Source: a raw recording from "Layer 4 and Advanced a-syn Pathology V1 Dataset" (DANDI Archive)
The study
Alpha-synuclein preformed fibrils, which seed Lewy-like aggregates, were injected into mouse primary visual cortex (V1). Neuronal calcium was then imaged in vivo to follow activity in layer 4 (another mouse line, 3-6 months) and at an advanced stage of pathology (Thy1-jRGECO1a mice, 11-13 months).

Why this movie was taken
It is one of many recordings in the advanced-stage set, not chosen for its content and possibly uneventful. Live Thy1-jRGECO1a mouse 1161, V1, 12 months after injection; fibrils or control is not stated. Two-photon imaging of jRGECO1a, a red calcium indicator in excitatory neurons that brightens when they fire; it does not label aggregates. The run is labelled DG, read as drifting gratings; stimulus times are not stored. Left: fluorescence, fixed contrast. Right: same field, dF/F above each pixel's 30th percentile, black 0% to white +52%; fine speckle is noise, embossed edges are tissue motion. Clip 0-59.6 s, 150 frames, 0.4 s apart, from raw frames 291-890 of 1500 (10 Hz), 4 averaged per frame, rigidly aligned (shifts up to 4 px) and smoothed in time and space, so brief events are blunted. Bleaching is not corrected. Scale not recorded; view may be rotated or mirrored.

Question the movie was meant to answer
During a visual stimulation run, does calcium signal in this V1 field change, and if so where, when and in how many places?

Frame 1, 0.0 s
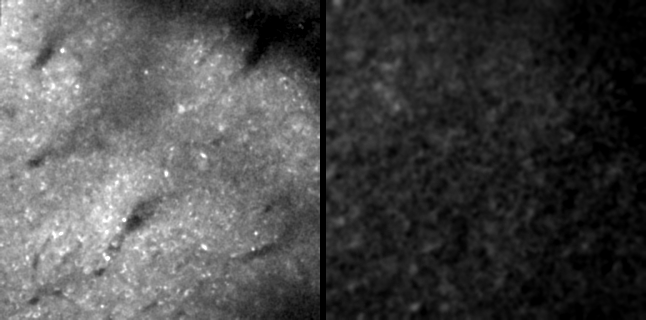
This is a patch of living mouse visual cortex in which excitatory neurons carry jRGECO1a. When these cells spike, calcium enters through voltage-gated channels and binds the indicator, which brightens quickly and then fades as pumps and buffers clear the calcium; in Thy1-jRGECO1a mice the half-decay was about 0.11-0.18 s [PMC6181368]. In healthy V1, drifting gratings drive sparse subsets of neurons tuned to orientation and direction, along with the dendrites and axons of the neuropil. Fibril-seeded alpha-synuclein could alter that drive by damaging synapses or shifting excitability, but this animal's treatment is unstated and aggregates are unlabelled.

Labelled processes fill the tissue with a nearly continuous glow, and few cell bodies stand out, so the plane is probably rich in neuropil. Blood vessels, which lack the indicator, cross it as dark streaks or shadows. The steady bright puncta may be indicator held in lysosomes, as reported for jRGECO1a elsewhere [PMC4846379], or lipofuscin in this aged brain; brightness alone does not make them active.

At this moment the network is moderately quiet but probably not silent: signal averages about 7% above baseline, spread as faint patches with no distinct soma or dendrite lit. Whether a grating is showing is unknown, so this could be a gap between stimuli or weak, sparse drive.

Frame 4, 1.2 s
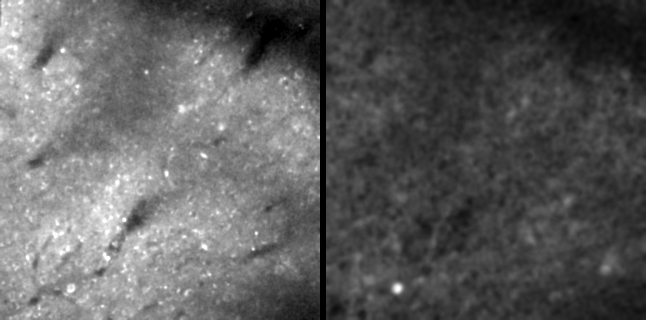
The network has left its resting level: one neuron is firing strongly while the surrounding neuropil becomes active almost everywhere at once. The cell, near the vessel branches low in the field, was faintly up at 0.8 s and is now the brightest spot in dF/F. In raw fluorescence it appears as a ring, as expected when calcium-bound jRGECO1a fills the cytoplasm around a dimmer nucleus. A weaker spot near the opposite edge may be a second cell. The plane therefore does contain cell bodies, which blend into the neuropil when silent.

The wider rise, from about 6% to 14% above baseline between 0.8 and 1.2 s, probably sums calcium in many dendrites and axons. In raw fluorescence the vessel shadow gains only a small fraction of what the neuropil gains, which argues against stray light from a stimulus screen. A grating onset or an arousal-related volley could both recruit the neuropil this broadly. Tissue structure stays in register, so displacement is not the main cause.

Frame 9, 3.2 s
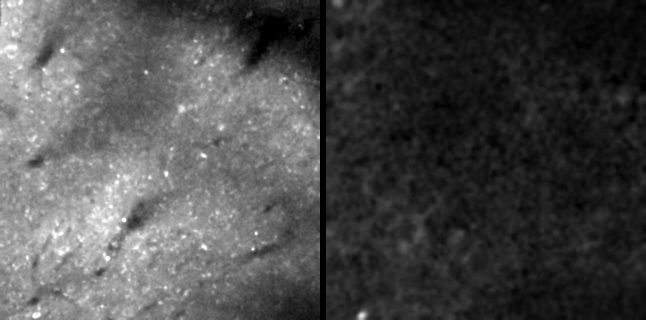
The network fires one brief, shared volley and then falls quiet. The neuropil peaks at 1.6 s, and by 2.0 s about half a dozen or more scattered foci, probably somata or thick dendrites, stand out as the surrounding glow declines. The first neuron stays bright through 1.6 s, dims at 2.0 s and has nearly faded by 2.4 s. By 2.8 s the field is back near rest. Clearance within about a second fits jRGECO1a decaying after spiking largely stops, rather than sustained drive. The staggered peaks suggest that cells joined the same volley at different moments, though averaging limits timing. A short stimulus response or a spontaneous or arousal-linked burst could each produce this.

A different neuron, at the border below the vessel branches, then starts firing at 2.8 s and is strong at 3.2 s, where raw fluorescence shows a bright ring-like body. It fires while the neuropil is quiet, so single cells here can be active outside the shared volley.

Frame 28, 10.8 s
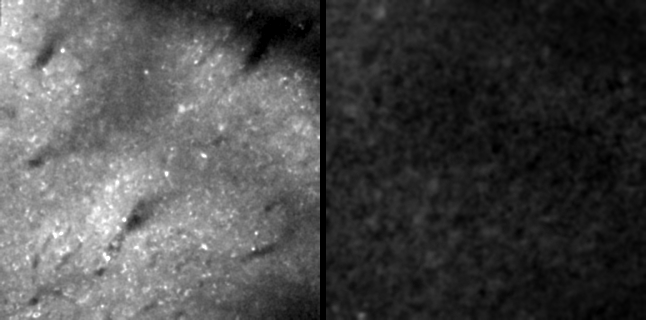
The network returns to shared activity at least twice, with partly different neurons each time, which makes the first volley look less like a one-off. By 4.4 s the neuropil has brightened again, and it stays raised until about 6.4 s. A neuron beside the large vessel shadow fires strongly at 4.4 s; at 5.6 s it is weaker while other foci, probably somata, light up deeper in the field. Activity has faded by 7.2 s, rises with several foci to a peak near 10.0 s, and is near rest at 10.8 s. Successive gratings recruiting differently tuned cells could do this, as could recurring arousal-linked or spontaneous bursts.

The neuron at the border that fired at 3.2 s is up again at 7.2 s and is rising at 10.8 s, each time while the neuropil is low. These bouts come about 4 s apart. It may prefer another stimulus phase or follow separate input, but three occurrences are too few to establish opposition.

From 7.6 to 8.4 s signal falls below baseline across the field, deepest at 8.0 s, at about -4%. Tissue structure stays sharp and in register, so reduced network drive is the likelier cause.

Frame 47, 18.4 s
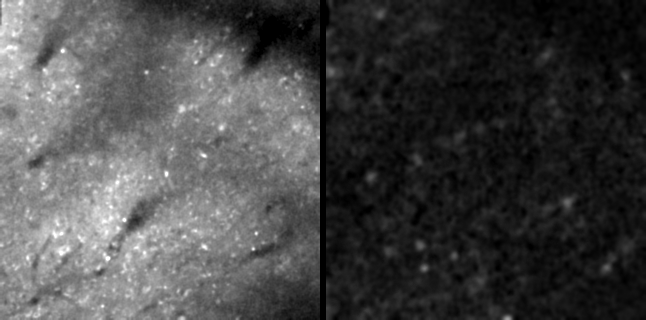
The network dips, rebounds as one, and then breaks into successive small sets of neurons. At 11.6-12.0 s the neuropil falls slightly below baseline almost everywhere, then rises broadly by 13.2 s and again, after a partial fall, near 15.6 s. Reduced shared drive followed by renewed input could explain this.

At 14.4 s a few neurons near the large vessel shadow fire, including a clear ring-shaped soma. The border neuron fires strongly at 14.8-15.2 s, as the neuropil sags between its two rises; this is its fourth bout, again about 4 s after the last. By 16.0 s a tight group near the lower vessel branches is bright, with clear cell bodies in raw fluorescence. Steady puncta blur between about 15.2 and 16.4 s, however, so tissue displacement probably adds to this group. At 17.2 s, with focus largely restored, other foci are scattered across the field, and the soma by the vessel shadow is up again. By 18.4 s mainly weak foci remain over quiet neuropil.

Somatic firing therefore outlasts the broad neuropil rise. Changing gratings driving differently tuned cells could produce this turnover, as could spontaneous activity passing between local groups.

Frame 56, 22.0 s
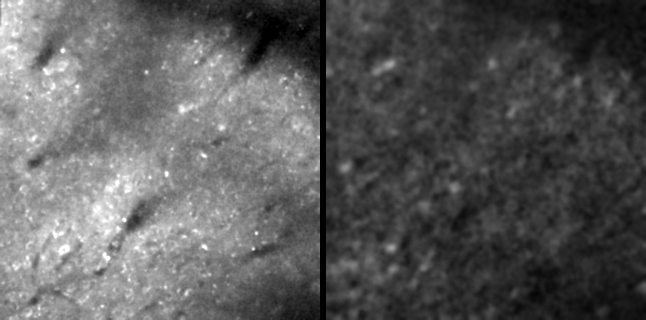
The network falls below its usual resting level and then recovers in another shared rise. Neuropil signal drops from 18.8 s, is below baseline almost everywhere by 20.0 s, returns near rest at 20.8 s and is broadly raised by 21.6 s. This repeats the dip and rebound at 12.0-13.2 s, so one explanation is cortical input that pauses and resumes, whether from stimulus gaps or changing arousal. Steady puncta and vessel profiles change contrast by only a few per cent, too little for focus alone to explain both phases.

One neuron beyond the lower vessel streak stays lit through 19.6 s and is faint at 20.0 s, so firing, or calcium left from it, outlasts the neuropil fall. The border neuron fires again at 19.2 s, as the neuropil sinks, keeping its spacing of about 4 s.

During recovery, a focus by the lower vessel branches is up at 20.8 s, strong at 21.6 s and weaker at 22.0 s, when a neighbouring ring-shaped soma and cells beside a short vessel across the field brighten. The new rise thus again recruits neurons in sequence.

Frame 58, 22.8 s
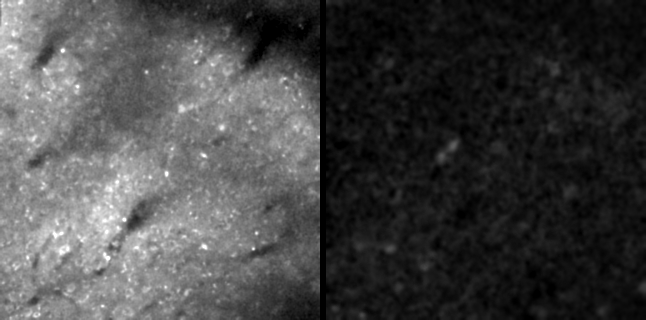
The shared volley ends over about a second, and the network returns to near rest. Neuropil signal peaks near 13% above baseline at 22.0 s, weakens modestly by 22.4 s and halves to about 5% by 22.8 s. The ring-shaped soma by the lower vessel branches and the cells beside the short vessel across the field fade along with the neuropil, leaving weak traces. This contrasts with earlier volleys, where somatic signal outlasted the broader rise.

Spiking probably stopped or slowed across much of the population, letting pumps and buffers clear calcium. Halving within 0.4 s is well within the speed of the indicator, whose half-decay in Thy1-jRGECO1a mice is about 0.11-0.18 s [PMC6181368], and vessel profiles and steady puncta show no focus change large enough to cause it.

Against this fall, two adjoining foci in mid-field strengthen, from faint at 22.4 s to clear at 22.8 s. They could be neighbouring neurons or parts of one thick dendrite active outside the shared volley, but no distinct soma appears there in raw fluorescence.

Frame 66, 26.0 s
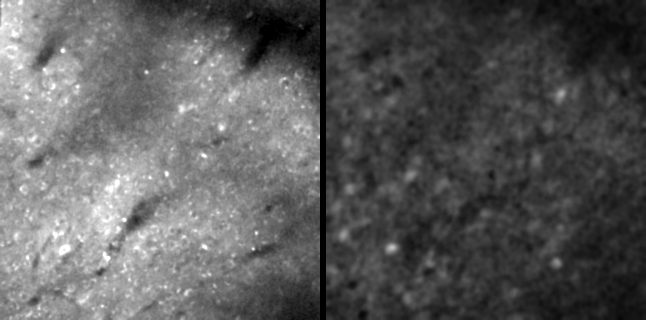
The network makes another dip and rebound, this time with a longer quiet phase. Neuropil is near baseline at 23.2 s, hovers at or just below it from 23.6 to 24.8 s, and is broadly raised by 25.6 s. Withdrawn and renewed shared input remains plausible, and the longer low phase suits a sustained pause better than a brief jolt. Vessel profiles and steady puncta change too little for displacement to explain the rebound.

Single cells stay active through the quiet. The border neuron fires at 23.2 s, again about 4 s after its last bout. Of the mid-field pair, one fades by 24.0 s, while its partner, or a cell almost on top of it, weakens and then brightens again as a rounder, soma-sized focus at 24.4-24.8 s. This favours separate neurons over one dendrite. Another focus by the lower vessel branches also peaks at 24.4 s.

As the neuropil recovers, the ring-shaped soma by the lower vessel branches goes from weak at 25.6 s to among the brightest at 26.0 s, and a focus near the large vessel shadow appears. This soma was also active around 22.0 s, so successive volleys can reuse neurons.

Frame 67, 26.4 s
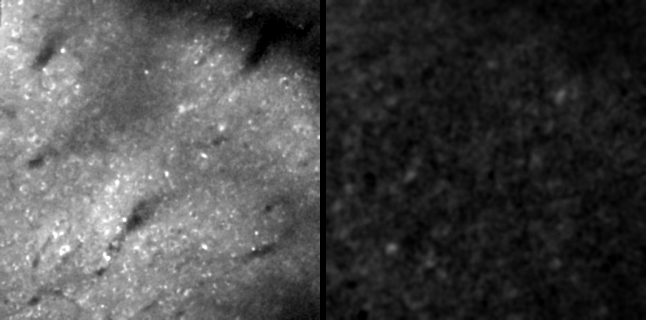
The shared volley collapses almost as soon as it has recruited its cells. Neuropil signal, broadly raised from 25.6 s, falls by about half within this one 0.4 s step, from 13% to 6% above baseline, so the strong phase of this activation lasted less than a second. The ring-shaped soma by the lower vessel branches loses much of its signal but still stands out, as do weaker traces of the mid-field focus and the cell near the large vessel shadow. Foci toward the border beside the ring-shaped soma nearly vanish.

Spiking has probably stopped or slowed in most of these cells. The strongest somata would then keep a visible calcium tail because they started highest, with no need for continued firing. No clearly new neuron appears.

As at 22.8 s, the fall is no faster than jRGECO1a can report once spiking stops, and vessel outlines, cell rings and steady puncta look largely unchanged, so a synchronous loss of drive is enough to explain it.

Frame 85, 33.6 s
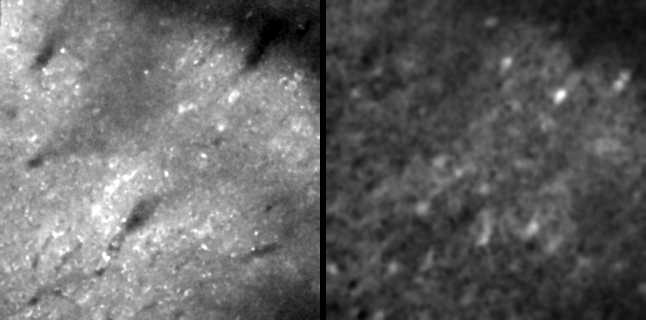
The network goes through two full dip-and-rebound cycles, and the second rebound is the stronger. Neuropil is below baseline by 27.2 s, rises broadly to about 11% at 29.2 s, is below baseline almost everywhere by 31.2 s, then climbs through 32.4 s to about 16% at 33.6 s. Shared input that repeatedly pauses and returns remains plausible. The border neuron fires near 27.2 and 31.2 s, both times in the dip, so it keeps its spacing of about 4 s out of step with the shared volleys.

In a cluster of ring-shaped somata by the border near the large vessel shadow, one cell leads from 28.4 s, is strongest at 28.8-29.2 s and stays lit at 30.0 s, so it joins the first rebound early and outlasts it. At 33.6 s an adjoining cell, apparently the one that fired at 4.4 s, becomes the stronger of the pair.

At 33.6 s the brightest neuron, near that shadow, lies where a focus stood at 26.0 s, which supports reuse across volleys. Other foci join in mid-field and near the lower vessel branches, but the previously dominant ring-shaped soma there stays quiet. A few streaky foci could be dendrites or slight displacement.

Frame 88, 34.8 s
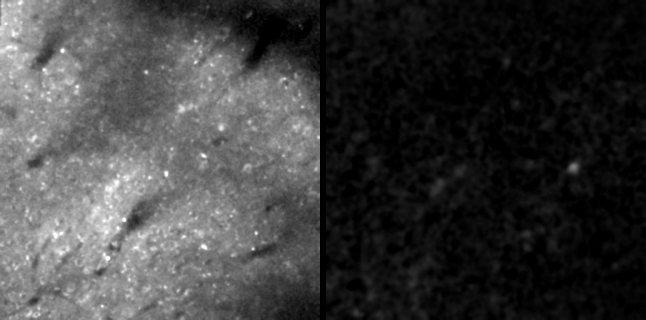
The shared volley ends while one more neuron is still being recruited. Neuropil stays broadly raised at 34.0 s, weakens at 34.4 s and is near baseline almost everywhere by 34.8 s. The neuron that was brightest near the large vessel shadow has already dimmed by 34.0 s and is nearly gone at 34.4 s, before the neuropil has fully fallen. The nearby border cluster fades more slowly.

Another neuron, in mid-field on the side toward that border, is faint at 34.0 s, strong at 34.4 s and still clear at 34.8 s, where raw fluorescence shows a faint ring-like body. Its rise against a falling background points to real, late spiking. The signal left at 34.8 s could be a calcium tail. Different tuning or local recurrent input could explain its lateness.

Input to the population has probably been withdrawn. The mid-field vessel segment and steady puncta keep nearly the same contrast through the drop, so focus change is not needed to explain it.

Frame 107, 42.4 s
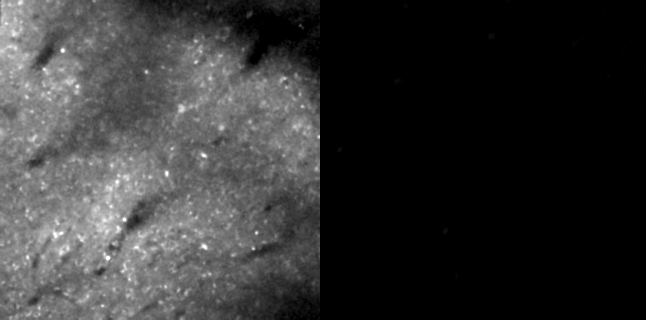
The network keeps cycling between shared activity and quiet, but these rebounds are weaker than the one at 33.6 s and closer together. At 36.0 s scattered neurons, probably, are up over near-resting neuropil. The whole field is below baseline at 37.2 s, rises modestly to about 5% at 38.4 s, drops at 40.0 s, rises to about 7% at 41.2 s and is low again at 42.4 s. Baseline is each pixel's 30th percentile rather than its silent floor, and bleaching is uncorrected, so dips below it need mean no more than quiet tissue.

The border neuron fires near 35.2 and 39.2 s, so it holds its 4 s spacing even while the shared rises falter.

A focus just beyond the lower vessel streak is active at 36.0 and 38.4 s, suggesting one neuron firing repeatedly, with a silent gap long enough for its calcium to clear. At 40.8-41.2 s the mid-field neuron that fired late at 34.4 s is up again, and other foci light up, including a pair of probable somata low in mid-field, while the neuropil rise is uneven and weakest around the lower vessel branches. Shared drive therefore still recruits a changing, partly reused set of cells.

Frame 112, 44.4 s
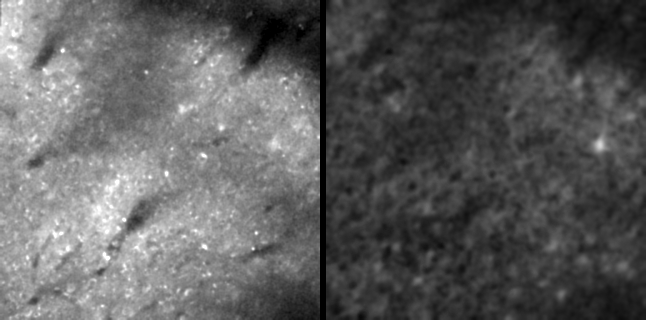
The network comes out of its pause in another shared rise, and one neuron is recruited far more strongly than the rest. Neuropil stays below baseline from 42.4 s, with only faint specks by 43.6 s, then brightens across almost the whole field at 44.0 s and further at 44.4 s. Renewed common input after more than a second of low drive would explain this. The border neuron gives only a weak bout during the pause, at 43.2 s, again 4 s after its last.

The leading neuron, in the tissue below the large vessel shadow, is weak at 44.0 s and the brightest focus at 44.4 s, so it joins with the neuropil instead of lagging behind it. Raw fluorescence shows a diffuse bright body there without a clear ring, perhaps a soma cut off-centre. A short streak pointing toward the vessel shadow could be its dendrite. A few weaker foci appear nearby.

Steady puncta stand out a little less as the neuropil brightens around them, but the small dark vessel profile keeps its contrast, so the rise is more likely calcium than a focus shift.

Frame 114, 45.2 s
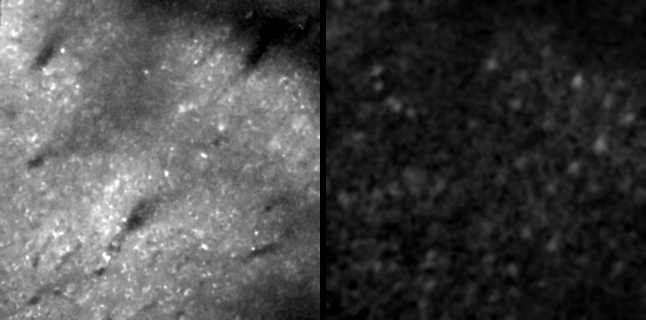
The shared volley reaches its end within about a second, and its neuropil component shuts down faster than many of its cells do. At 44.8 s the neuropil is still broadly raised and the leading neuron below the large vessel shadow still dominates, while foci nearer that shadow and beside the short vessel across the field strengthen, so recruitment continued after the leader. By 45.2 s neuropil has fallen by more than half, from about 14% to 6% above baseline. The leading neuron has lost much of its signal, and its probable dendrite, still aligned with the body at 44.8 s, has almost vanished.

A dozen or so weak, soma-sized foci remain. Most are probably calcium tails unmasked as the surrounding glow falls. One just toward mid-field from the leader, not distinct at 44.4 s, is the neuron that fired late at 34.4 s, so it again stands out as a shared volley declines.

Common input has probably been withdrawn. Small dark vessel profiles and steady puncta hold their contrast, which leaves no need for a focus shift to explain the drop.

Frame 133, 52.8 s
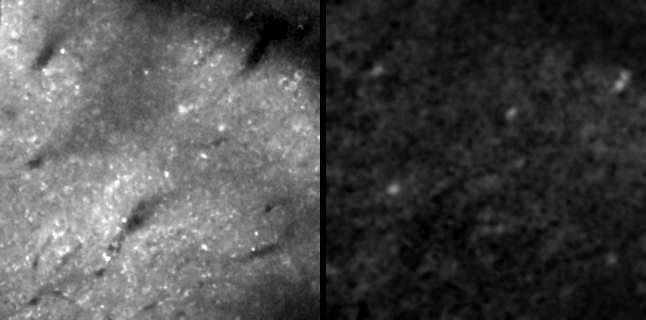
The network runs through another full pause-and-volley cycle and begins a weaker one. Neuropil is deepest below baseline at 46.0 s, still low at 46.4 s and near rest at 47.6 s, when two foci by the lower vessel branches are already lit and the border neuron is finishing a bout. By 48.8 s it is broadly raised, strongest beside the large vessel shadow, where several probable somata light up. Their slightly streaky shapes and a clear blurring of steady puncta from about 47 to 49 s show that displacement adds to this signal. By 50.4 s the neuropil is quiet while other foci, mostly on the far side of the field, remain active, and the border neuron fires at 51.2 s. All but one small round focus are gone at 51.6 s.

At 52.8 s, over only a mild neuropil rise, two adjoining ring-shaped somata in the border cluster near that shadow become bright. The pair also lit up at 33.6 s, another sign that neurons are reused.

Most shared rises have come roughly 4 s apart, and the border neuron has kept to 4 s throughout. So steady a beat leans toward drive from repeated gratings, although a slow internal rhythm could look similar.

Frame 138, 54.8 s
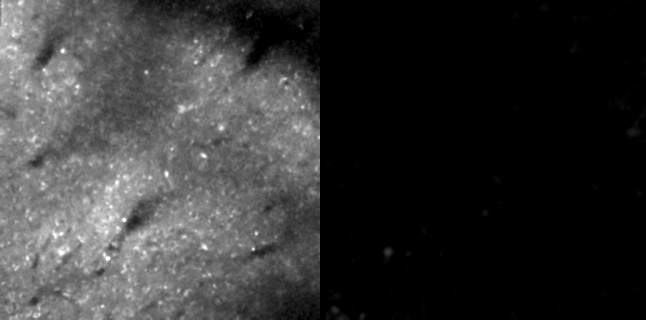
The network completes the weaker volley as a relay of small neuron sets, then drops into one of its deeper quiet phases. The mild neuropil rise holds through 54.0 s, but its cells turn over: the two adjoining somata in the border cluster and a mid-field focus fade over 53.2-53.6 s, while a body near the large vessel shadow lights up at 53.6 s. Foci beside the lower vessel follow, one of them strongest around 54.0-54.4 s. Successively driven or locally recruited cells could produce this sequence.

Neuropil falls by 54.4 s and is below baseline almost everywhere by 54.8 s, probably because shared input is withdrawn; vessel outlines and steady puncta change little. Beyond the lower vessel branches, one focus, faint at 54.0 s, remains at 54.8 s with a bright body in raw fluorescence, so it is probably a neuron whose firing, or calcium tail, outlasts the shared volley.

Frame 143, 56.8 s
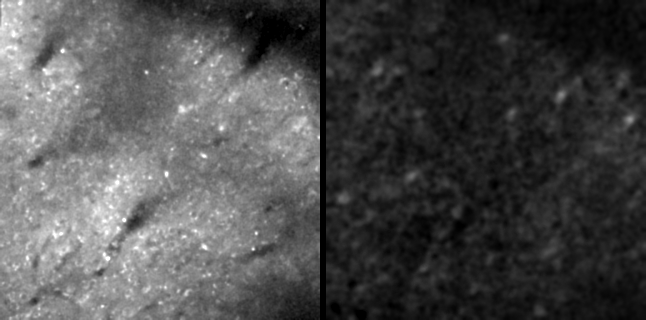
The network stays silent for about a second, then shared activity returns and recruits cells in steps. The neuron beyond the lower vessel branches fades through 55.2 s and is gone by 55.6 s, so its leftover signal was probably a calcium tail or its last spikes, not a new bout of firing. The border neuron gives a small bout at 55.2 s, once more in the quiet and 4 s after its last. Neuropil is below baseline almost everywhere through 55.6 s, shows faint specks at 56.0 s, then brightens broadly at 56.4 s and further at 56.8 s.

At 56.4 s the clearest focus, probably a soma, lies near the border below the large vessel shadow, close to but offset from one that was fading at 55.2 s, which favours a neighbouring cell. By 56.8 s others join, including two in the tissue below that shadow and a group beside the short vessel across the field.

This timing fits the earlier spacing of about 4 s and renewed common input. Steady puncta and the mid-field vessel profile keep their contrast, so the rise is probably calcium rather than a focus shift.

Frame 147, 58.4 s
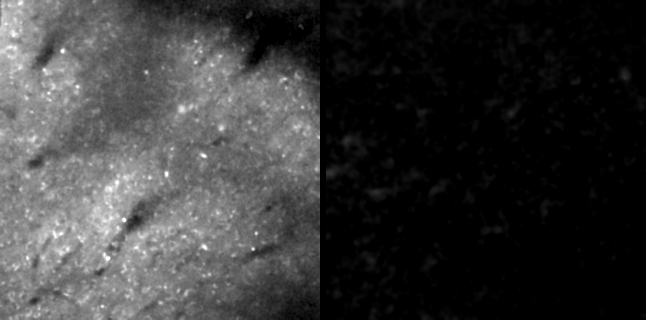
The network reaches the peak of this volley with its cells still turning over, then drops into another deep quiet phase. Neuropil is broadly raised through 57.2-57.6 s, weakens at 58.0 s, and is at or below baseline almost everywhere by 58.4 s. The border focus that led at 56.4 s is already fading by 57.2 s. Of the two foci in the tissue below the large vessel shadow, one peaks at 56.8-57.2 s and is nearly gone by 57.6 s, while the other peaks at 57.2 s and stays lit to 58.0 s; a further focus nearer the shadow brightens at 57.6 s. On the far side of the field, one probable soma peaks at 57.2 s, a second at 57.6 s, and a neighbour stands out at 58.0 s as the neuropil falls. By 58.4 s only faint remnants are left, probably calcium tails.

Brief firing by cells joining at different times, followed by withdrawal of shared input, fits this sequence. Vessel profiles and steady puncta hold nearly constant through the final drop, so it probably reflects calcium.

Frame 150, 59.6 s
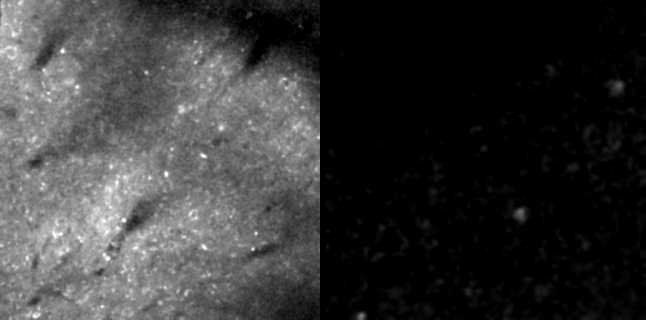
The network stays in its deep quiet phase, then individual neurons begin firing before the neuropil has recovered. Remnants of the last volley are gone by 58.8 s, and the field is below baseline almost everywhere through 59.2 s, consistent with continued withdrawal of shared input. Only the border neuron below the lower vessel branches is faintly up at 59.2 s. By 59.6 s it is clear, joined by one focus in mid-field and one in the border cluster near the large vessel shadow; raw fluorescence shows ring-shaped bodies at or near all three. The first is the neuron that fired at 3.2 s, and it has now fired about every 4 s across the whole clip, mostly over quiet neuropil.

Faint neuropil specks return around the lower vessels and toward that border, while the opposite side stays low. This may be the start of another volley, 3.2 s after the last began, but the clip ends here; its last frame is smoothed less than the others, which makes cell rings look crisper. Across the clip, shared activity recurs with changing, partly reused neurons. So regular a beat suggests repeating grating cycles, but without stimulus times the link stays an inference.

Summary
Excitatory neurons in this V1 field alternate between shared activity and quiet on a beat of about 4 s. Spikes open calcium channels and jRGECO1a brightens; when firing stops, pumps and buffers clear the calcium. Neuropil probably sums many dendrites and axons, while brighter foci are mostly single somata. The largest volley rose from 0.8 s, peaked at 1.6 s (about 20% above baseline) and ended by 2.8 s. Further broad rises came at 4.0-6.4, 10.0, 13.2-15.6, 22.0, 26.0, 29.2, 33.6, 44.8, 48.8 and 57.6 s (11-16%), with weaker ones near 38.4, 41.2 and 53.6 s. Between most of them the field fell below its 30th-percentile baseline, deepest near 8.0, 20.0, 31.2, 37.2, 42.0, 46.0, 51.6, 55.6 and 59.2 s. Each volley recruited a partly different set of neurons, often in sequence, and some cells were reused. One border neuron fired every 4 s, mostly in the quiet phase. Renewed and withdrawn common input fits the cycle. Tissue displacement was clear only near 15.2-16.4 and 47-49 s.

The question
The movie answers this largely, but not with proof of cause. Calcium signal does change: broadly in the neuropil, roughly every 4 s, and locally in anything from one to about a dozen or so obvious foci at a time. Compare quiet at 20.0 or 46.0 s with the broad rises at 22.0 and 33.6 s; the field at 52.8 s shows distinct cells over weak neuropil, and 59.6 s shows three main foci over a low background. Active sites are scattered, with repeats near the large vessel shadow and by the lower vessel branches. I cannot give a total cell count. The same beat of about 4 s appears in four other grating recordings, from this mouse and two others, and here many local sites lock to it. That favours a repeating stimulus cycle over an internal rhythm; gratings elsewhere drive V1 neuropil more reliably than single cells [PMC5519560]. Stimulus times are not stored, so this remains an inference, and fibril effects cannot be judged.

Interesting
1. The ring-shaped neuron at the border below the lower vessel branches fired near 3.4, 7.2, 11.2, 15.2 s and then every 4.0 s to 59.6 s, about 2 s out of step with the shared volleys. It may respond to grating offset or another stimulus phase. Confidence in the timing is high, in the cause low. Align all 1500 frames to logged stimulus times and compare with gray-screen trials.

2. Shared volleys reuse particular cells. A mid-field neuron stood out late at 34.4 and 45.2 s and was also up at 40.8 s; two adjoining somata near the large vessel shadow lit together at 33.6 and 52.8 s, yet one led alone at 28.8 s and the other at 4.4 s, so they only partly share drive. Confidence is moderate. Segment the cells, correct neuropil contamination and test their tuning against grating direction.

3. Neuropil often halved within 0.4 s (22.8, 26.4, 45.2 s). This suits synchronous silencing, because jRGECO1a half-decay in Thy1 mice is about 0.11-0.18 s [PMC6181368], and vessel profiles and steady puncta hardly changed. Blood absorption is not excluded. Image a calcium-insensitive fluorophore alongside, with pupil and locomotion recordings.

